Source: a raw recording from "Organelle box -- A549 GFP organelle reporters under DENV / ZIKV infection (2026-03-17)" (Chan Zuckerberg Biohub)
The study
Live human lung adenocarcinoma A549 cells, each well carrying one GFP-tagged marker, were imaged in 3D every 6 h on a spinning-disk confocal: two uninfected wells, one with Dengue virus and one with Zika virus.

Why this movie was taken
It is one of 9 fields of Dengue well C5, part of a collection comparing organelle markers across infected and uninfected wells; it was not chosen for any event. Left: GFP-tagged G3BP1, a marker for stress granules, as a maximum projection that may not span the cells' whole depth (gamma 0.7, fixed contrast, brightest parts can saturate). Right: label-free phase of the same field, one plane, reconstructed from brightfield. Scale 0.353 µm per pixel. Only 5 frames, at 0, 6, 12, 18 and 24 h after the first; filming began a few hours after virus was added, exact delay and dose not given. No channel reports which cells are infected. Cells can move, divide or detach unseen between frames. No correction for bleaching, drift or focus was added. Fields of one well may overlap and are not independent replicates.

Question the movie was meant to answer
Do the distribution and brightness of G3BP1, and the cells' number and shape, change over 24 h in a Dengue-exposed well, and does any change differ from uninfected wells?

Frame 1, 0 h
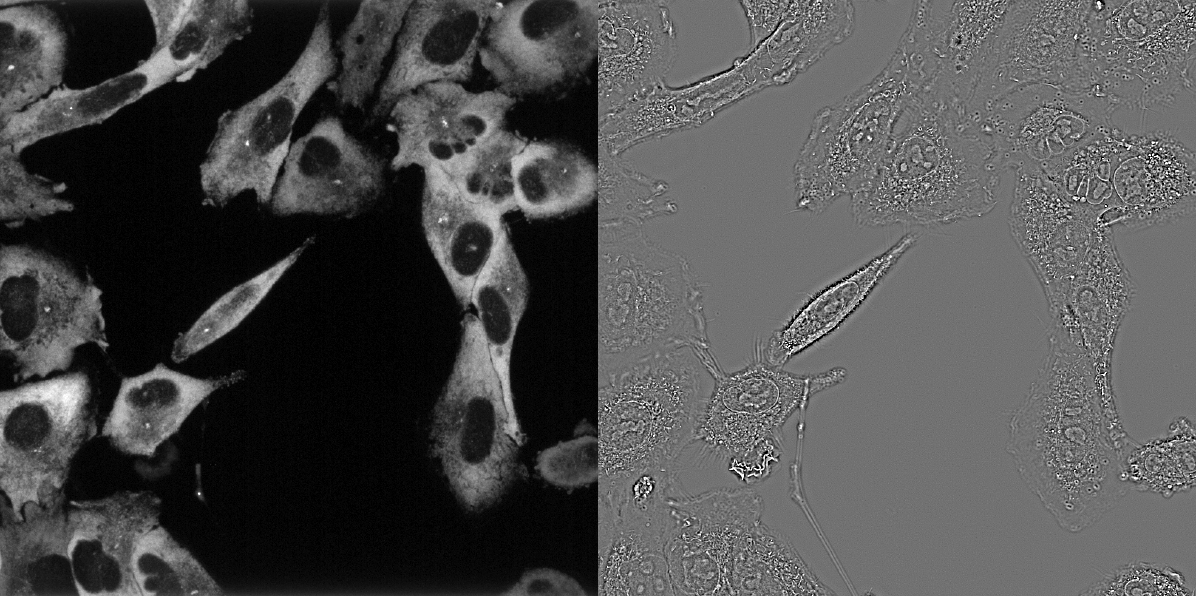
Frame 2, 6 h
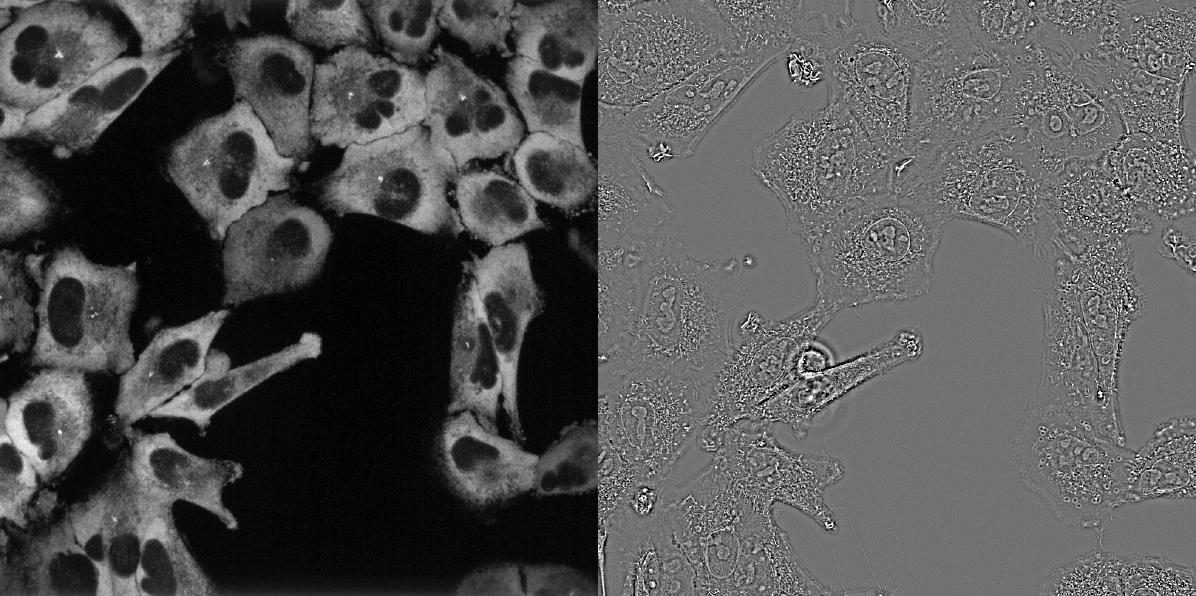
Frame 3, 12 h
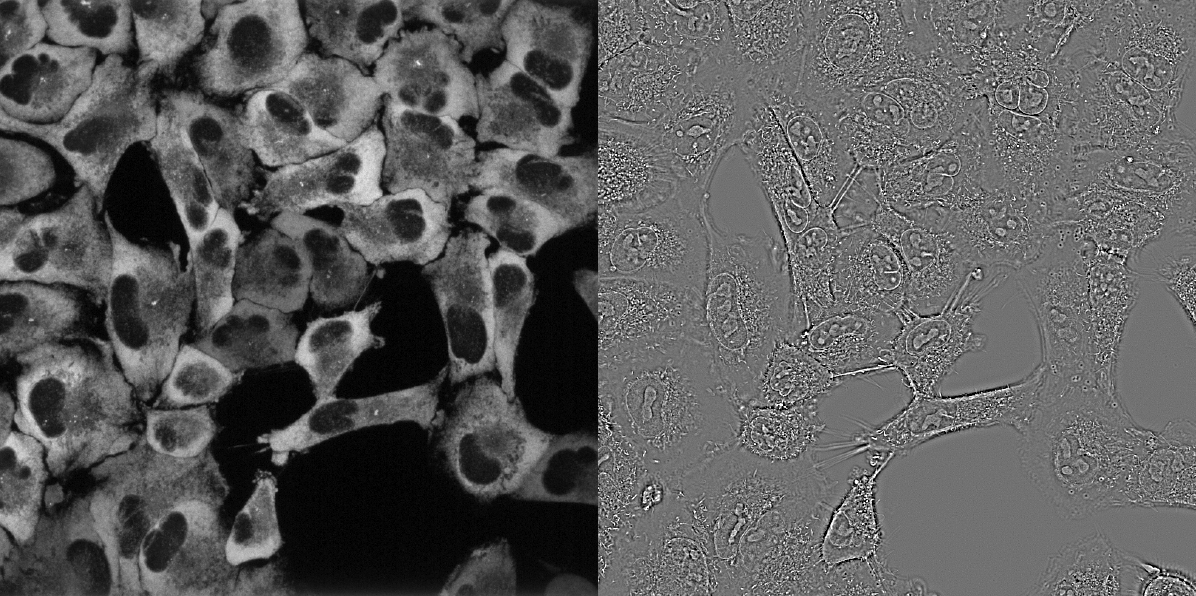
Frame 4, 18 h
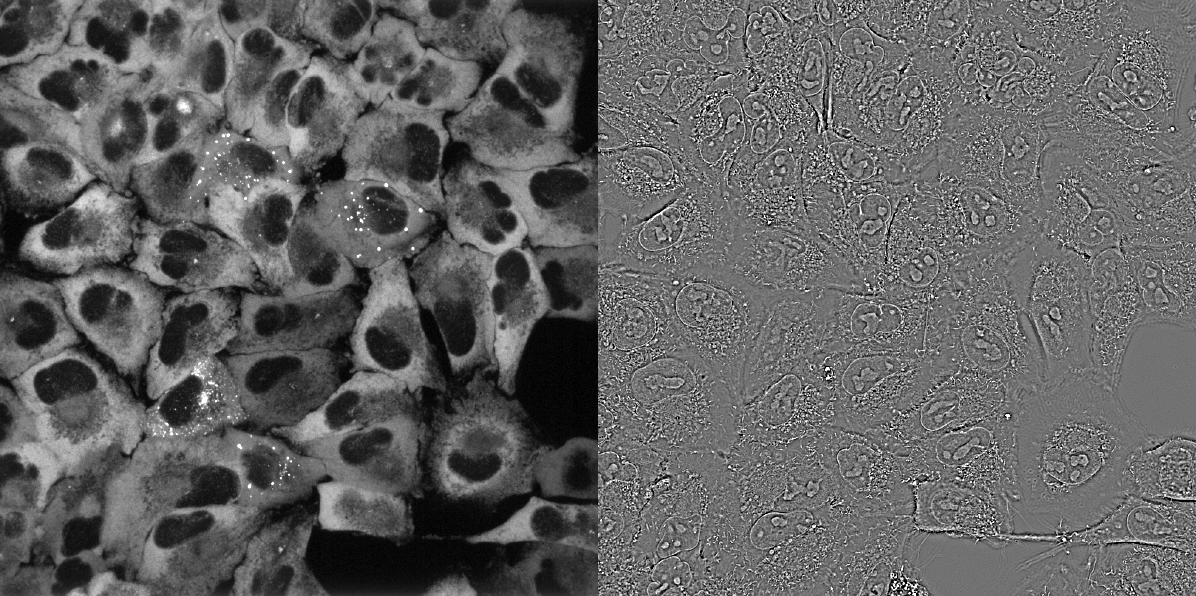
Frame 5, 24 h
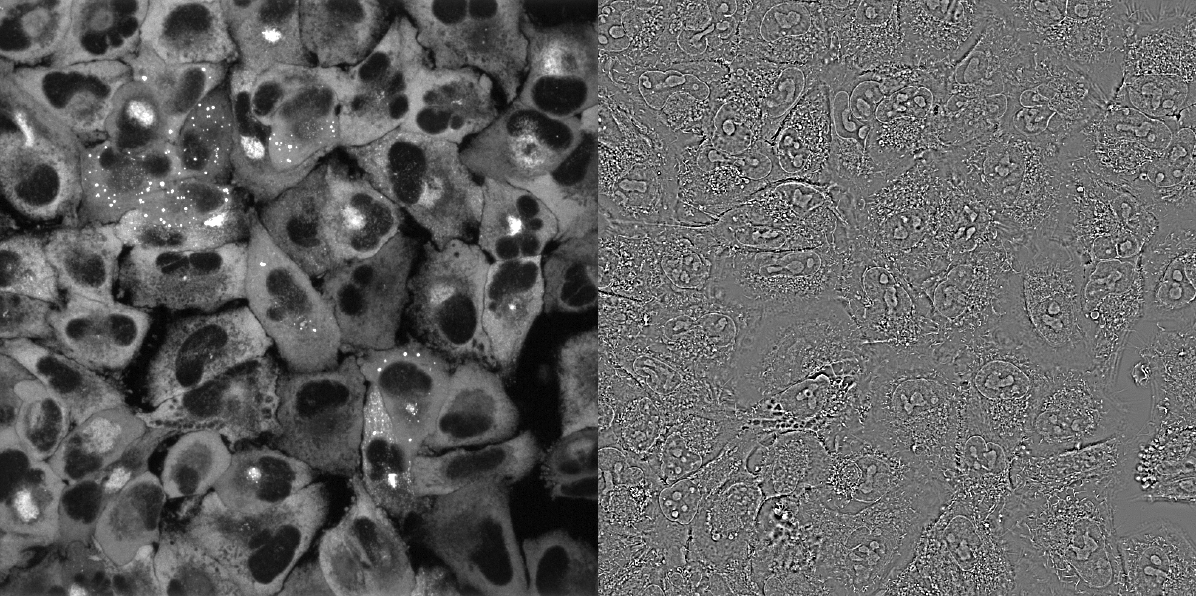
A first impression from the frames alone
One juxtanuclear region may switch from excluding G3BP1 to collecting it. Seen: at 12-18 h several cells have a smooth, rounded zone with less G3BP1 than the cytoplasm but more than the nucleus. At 24 h the same site in many cells holds haze, clustered specks or a compact bright body, while a few cells still have only the smooth zone. Inference: the static forms could be an ordered series, in which crowded membrane first excludes soluble G3BP1 and later captures it as viral RNA accumulates or is exposed. Uninfected cells have a looser zone, and the same cells were not traced through the change.

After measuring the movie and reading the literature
Pale area beside nucleus sometimes fills with G3BP1
In Dengue-exposed cells followed for six hours, the pale area beside the nucleus, which uninfected cells also have, became a bright patch of the stress-granule protein G3BP1 in 5 of 13 hand-picked cells, but only 2 of those 5 clearly showed a smooth rounded zone first.

The decisive tests (ER and dsRNA markers, infection status, FRAP, faster sampling) cannot be run on this record, and uninfected cells were not traced between frames. One prediction came out against the proposal: three of five cells that formed a patch lacked a clear smooth zone six hours earlier.

G3BP1 is normally spread through the cytoplasm and gathers into stress granules when translation stops. The first reader saw a pale rounded zone beside the nucleus at 12-18 h and bright patches at the same kind of site at 24 h, and proposed one site that first excludes and later collects the protein.

The forms are there. I linked 13 cells with a pale area at 18 h to 24 h by nuclear shape and neighbours, choosing them by eye, partly for their outcome. Five had a patch at 24 h: G3BP1 relative to bright cytoplasm rose 0.55 to 1.24, 0.37 to 1.27 (rim of a dark-centred patch), 0.71 to 1.99, 0.45 to 2.26 and 0.53 to 2.45. Eight had none; some filled towards cytoplasmic level (0.58 to 1.08, 0.46 to 0.94), others stayed pale (0.51 to 0.36). So patches can arise at the former pale area, in some cells.

The pale area itself is not viral: 20 uninfected zones had median 0.48 and reached 0.75, covering the exposed cells' 18-h values. Smoother texture is not zone-specific, since cytoplasm differed as well. Large patches were not seen in two uninfected fields; saturated pixels at 24 h were 1 and 8 there, 561-785 in Dengue fields. Automatic counts were not specific.

The order is probably not one-way. Of three linked cells with a central patch or cluster at 18 h, two had a pale zone at 24 h (2.71 to 0.59, 1.25 to 0.67) and one gained a larger patch while losing peripheral granules. The two reversal links are likely, not certain, and the projection may miss part of the cell, so a patch leaving the imaged depth could mimic loss. Projection could also turn overlying nucleus into the rounded zone of compact 12-h cells; it cannot easily make saturated patches.

Best reading: reversible G3BP1 gathering at the normal juxtanuclear membrane area. Viral ER and RNA as cause are inferred from print: ER and dsRNA concentrate there in flavivirus infection and Zika sites carry G3BP1. The nearest paper shows exclusion from coronavirus replication organelles and condensation with viral RNA when translation is blocked. What remains is a live Dengue-exposed example from one well.

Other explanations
1. The pale area is only ordinary Golgi/centrosome cytoplasm and patches form there by position, with no special excluding stage. For: same depth uninfected; B, C, D looked ordinary before patching. Against: rounded cores and evenly filled zones (A, K, L, S3) were not noticed in the two uninfected fields. About 40%; overlaps the best explanation.
2. Stress-granule or RNase L-body cycling, the patch being coalesced granules. For: Q, R1, R2; A549 cells form RNase L-dependent G3BP1 bodies (PMC10830107). Against: A and K showed no granules at 12 or 18 h, though 6 h gaps could hide them. About 25% as main route.
3. Wrong cell links across 6 h. For: cells move tens of pixels and divide. Against: nuclear lobes and neighbours agree for A-D and K. About 10% for these, 30% for R1 and R2.
4. Projection or focus. The archive projection may not span the cell, so a patch leaving the slab could mimic reversal, and nucleus above or below could mimic a rounded zone. Against: patches are far brighter than cytoplasm and beside sharp nuclei. Under 5% for patches; about 20% for reversals; about 40% for the compact 12-h zones.
5. Reporter aggregation or dying cells. For: some exposed cells are vacuolated. Against: no large patch in uninfected wells with the same reporter. About 5%.

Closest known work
Nearest: PMC10830107 (opened at passages): G3BP1 excluded from the SARS-CoV-2 replication organelle, and viral RNA co-condensing with G3BP1 when translation initiation is blocked. Same two states; differs in virus, drug induction, and not one live Dengue site.
PMC6613768 (opened at passages): G3BP1 at Zika dsRNA/NS5 sites and in isolated replication complexes; fixed Huh7 at one day, no earlier stage.
PMC10754076 (opened at passages): flavivirus ER concentrates live into one perinuclear site with dsRNA and NS proteins; passages read do not follow G3BP1.
PMC4081823 (opened at passages): G3BP1 with Dengue sfRNA in cytoplasmic puncta; fixed Huh7.
PMC12282152 (opened at passages): perinuclear then asymmetric G3BP1 with arterivirus dsRNA; fixed, other virus.
PMC13387004 (opened at passages): G3BP1 reaches HCV lipid droplets hours after Core; other virus and site.
PMC11962251 (review, opened at passages): flaviviruses recruit G3BP1 to replication sites; HCV granules oscillate; Dengue granules are delayed.
PMC5225315 (a check returned only references; abstract): Dengue/Zika repress translation while uncoupling stress responses.
Left as new: single live Dengue-exposed cells showing patch arrival at, and probable loss from, the juxtanuclear pale area.

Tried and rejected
Automatic patch counts were not specific. Top-hat scored uninfected fields like Dengue fields. Local ratio gave 17, 14, 15 patches at 24 h in Dengue against 3 and 4 uninfected, but also 8-20 in Dengue at 0 h, where no patch is seen, so it was not used as support. Texture was rejected as a zone mark because cytoplasm differed too. Hand discs for B and C in a check missed the patch or zone and were re-placed after seeing the result in a check. Links left out as unsafe: main cell at (75,410), the main 18-h granule cells, the compact 12-h cells, the DENV_4 pair at (90,200). Phase crops showed coarse vesicles by some zones but no clear zone counterpart.

